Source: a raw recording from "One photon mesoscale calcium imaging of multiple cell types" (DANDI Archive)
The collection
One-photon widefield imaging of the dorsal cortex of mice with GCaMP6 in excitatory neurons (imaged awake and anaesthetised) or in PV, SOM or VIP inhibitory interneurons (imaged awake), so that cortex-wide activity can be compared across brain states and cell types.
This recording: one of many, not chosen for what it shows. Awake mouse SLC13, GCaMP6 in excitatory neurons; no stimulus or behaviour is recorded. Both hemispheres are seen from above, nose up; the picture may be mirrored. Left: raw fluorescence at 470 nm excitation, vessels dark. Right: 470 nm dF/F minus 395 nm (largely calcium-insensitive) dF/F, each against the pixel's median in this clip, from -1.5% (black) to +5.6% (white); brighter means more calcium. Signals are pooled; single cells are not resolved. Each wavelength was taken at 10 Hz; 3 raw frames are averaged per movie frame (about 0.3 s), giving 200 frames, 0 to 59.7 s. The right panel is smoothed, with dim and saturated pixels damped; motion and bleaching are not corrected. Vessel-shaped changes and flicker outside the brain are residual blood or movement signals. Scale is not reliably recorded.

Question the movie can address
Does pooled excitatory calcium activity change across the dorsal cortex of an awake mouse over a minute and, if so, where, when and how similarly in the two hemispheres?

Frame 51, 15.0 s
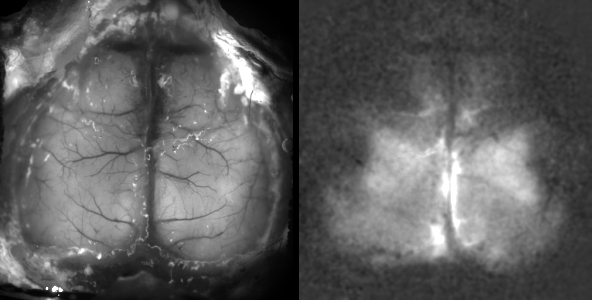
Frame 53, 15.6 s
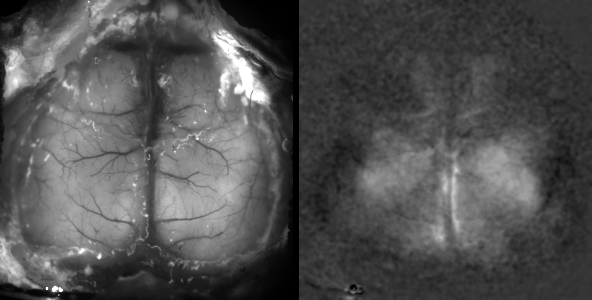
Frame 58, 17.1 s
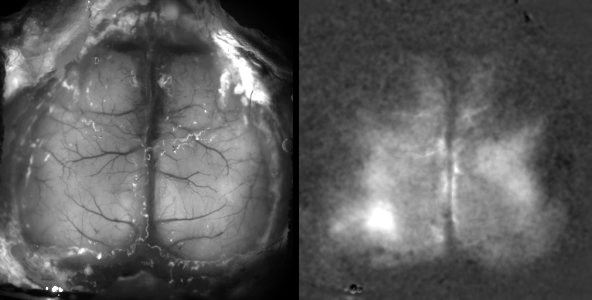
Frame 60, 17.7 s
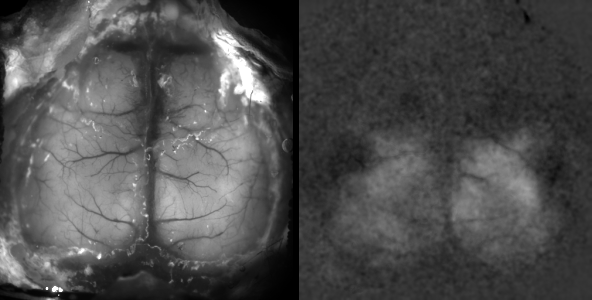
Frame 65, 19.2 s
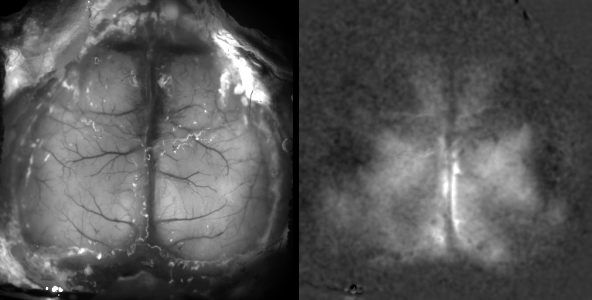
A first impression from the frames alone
A compact one-sided burst of about 0.5 s, followed at once by contraction of the active network. Seen: at 17.1 s one posterolateral population exceeds the display range from about 1.2% one frame earlier, while the matching area opposite reaches only about 2%. By 17.7 s it has nearly merged with its surroundings, frontal cortex is at its median and the midline strips are gone. The notes put the jump in the 470 nm signal without a rise in the reference. It is the sharpest and most one-sided calcium event in the movie. Inference: it could be one-eye or whisker-association input, a local spontaneous burst, or an abnormal interictal-like discharge followed by suppression. Known: some transgenic GCaMP6 lines show aberrant large, brief cortical events (Steinmetz et al. 2017). The mouse line is not given, and one event cannot show that the burst caused the contraction.

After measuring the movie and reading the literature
A one-sided flash at the back of cortex
In an awake mouse, a patch at the back of one hemisphere flashed with calcium signal for about half a second without an equal flash opposite; weaker one-sided flashes occur in the other movies, and whether such flashes cause the wider dimming that follows is not settled.

What could not be tested comes first: there is no eye, whisker or stimulus record, no electrical recording, no genotype for this mouse, and no separate 10 Hz channels. The cause of the flash is untested.

What is seen: at 17.1 s a compact posterolateral patch in one hemisphere, probably visual cortex by position, brightened from about 1% to more than 5% in one 0.3 s frame and was near its earlier level two frames later. The matching patch opposite reached about 2%. The display clips 40% of the pixels in the patch, so the peak is a lower bound. The rise is in raw 470 nm, the rebuilt 395 nm signal does not rise, nothing shifted by more than a few hundredths of a pixel, and areas off the brain did not flash. Averaging three raw frames blurs its length but cannot make a one-sided patch. This is one event in one movie.

Signal elsewhere rose on both sides in the same frame and fell over the next two, with the active area shrinking from 0.61 to 0.11 and recovering by frame 62. The fall is steep, 2nd of 193 after adjusting for level and rise, but frames 51 and 81 lead to drops of the same size without such a flash. Part of the frontal and midline change is blood or movement signal.

Under one fixed rule, one-sided posterior events also appear in 5 of 5 other movies, 15 events, of which I viewed five. At least one of those is largely bilateral. All those in excitatory-line mice have smaller focal rises.

One result went against my first reading. In the five excitatory-line movies, 11 of 13 one-sided events were followed by more anterior decline than expected, against 41 of 73 two-sided ones (P = 0.02); a looser detector had found nothing. The association is weaker without this clip (P = 0.051), gone without SLC10 as well (P = 0.11), and absent at lower thresholds. The network starts higher before such events and does not end lower. I read it as flashes falling late in raised activity, not as shown suppression, and have lowered my confidence.

The nearest paper I opened reports mostly bilateral ongoing activity that is less bilateral in monocular V1, with unilateral visual responses added on top (PMC6510533). What remains is a strong single example and an unconfirmed association. An interictal-like event is possible, since a genotype reported for mice with the SLC name showed aberrant events in 1 of 5 mice, but those recur, are bilateral and favour anterolateral cortex. The full runs at 10 Hz with eye and whisker video would decide. The source paper was not found.

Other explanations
1. The flash promotes network decline, or both follow one cause (about 15%). For: 11 of 13 events, P = 0.02; frame 58 ranks 2 of 193 after adjustment. Against: similar drops at frames 51 and 81, no lower level afterwards, threshold-dependent.
2. Interictal-like event (about 10%). For: brief, most prominent peak of the clip; a paper using the SLC name with 470/395 nm at 10 Hz gives Slc17a7-cre/Camk2a-tTA/Ai93 (that this mouse is the same is inference), and 1 of 5 such mice had events. Against: reported events recur at about 0.1-0.5 Hz, are nearly always bilateral, mostly anterolateral and above 10%; here 1 posterior, one-sided event in 60 s.
3. Movement, blood or optical artefact at the focus (about 5%). Against: checks. For part of the frontal and midline change it is supported.
4. Something else, e.g. lateralised whisker or sound response (about 5%): not testable.

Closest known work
Nearest: PMC6510533 (opened, keyword passages). Ongoing mouse cortical activity is largely bilateral, less so in monocular V1; unilateral visual responses add to bilateral fluctuations, which continue. Same: lateralised posterior activity on a bilateral background. Differs: task, averages and correlations. Left as new: one unusually strong spontaneous example, and an unconfirmed association with decline.
PMC5604087 (opened): brief aberrant events in GCaMP6 lines. Same: brief, large. Differs: recurrent, bilateral, usually anterolateral, larger.
PMC9534749 (opened, keyword passages): saccades drive many V1 neurons even on a grey screen. Same: visual-cortex drive without external stimulus. Differs: unit recordings in one hemisphere.
PMC5550430 (abstract only): drug-induced focal events in V1, far larger than visual responses. Differs: induced.

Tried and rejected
- Displacement: at most 0.08 px. Off-brain flash: none.
- 395 nm rise at the focus: none in the rebuilt signal.
- Recurrence at the focus or its mirror: none above 0.30.
- Loose-detector test of network decline: null in five movies, P 0.18-0.66, but that detector also took broad bilateral peaks (SLC10 frame 55). The strict test reversed this null; robustness in a check. Time-reversed control shows no such effect (P = 0.87), so a simple symmetric peak does not explain the strict result.
- Separate amplitude-width cluster: the tall narrow points are pixels of frame 58; SLC10 frame 90 is taller (7.2) at a similar site but largely bilateral.
- Processing: each movie frame averages 3 raw frames, so a shorter, larger event would look weaker and about this long; duration is known only as up to two frames. The 470 and 395 nm frames are not simultaneous, so a very brief light leak in 470 only is not formally excluded, though the patch shape, the fading in frame 59 and dark off-brain areas argue against it. The 1.5 px smoothing cannot make a 45 px patch. The clip median sets the baseline, so the absolute level is relative, but the jump and asymmetry do not depend on it. The 60 s excerpt cannot give a rate.

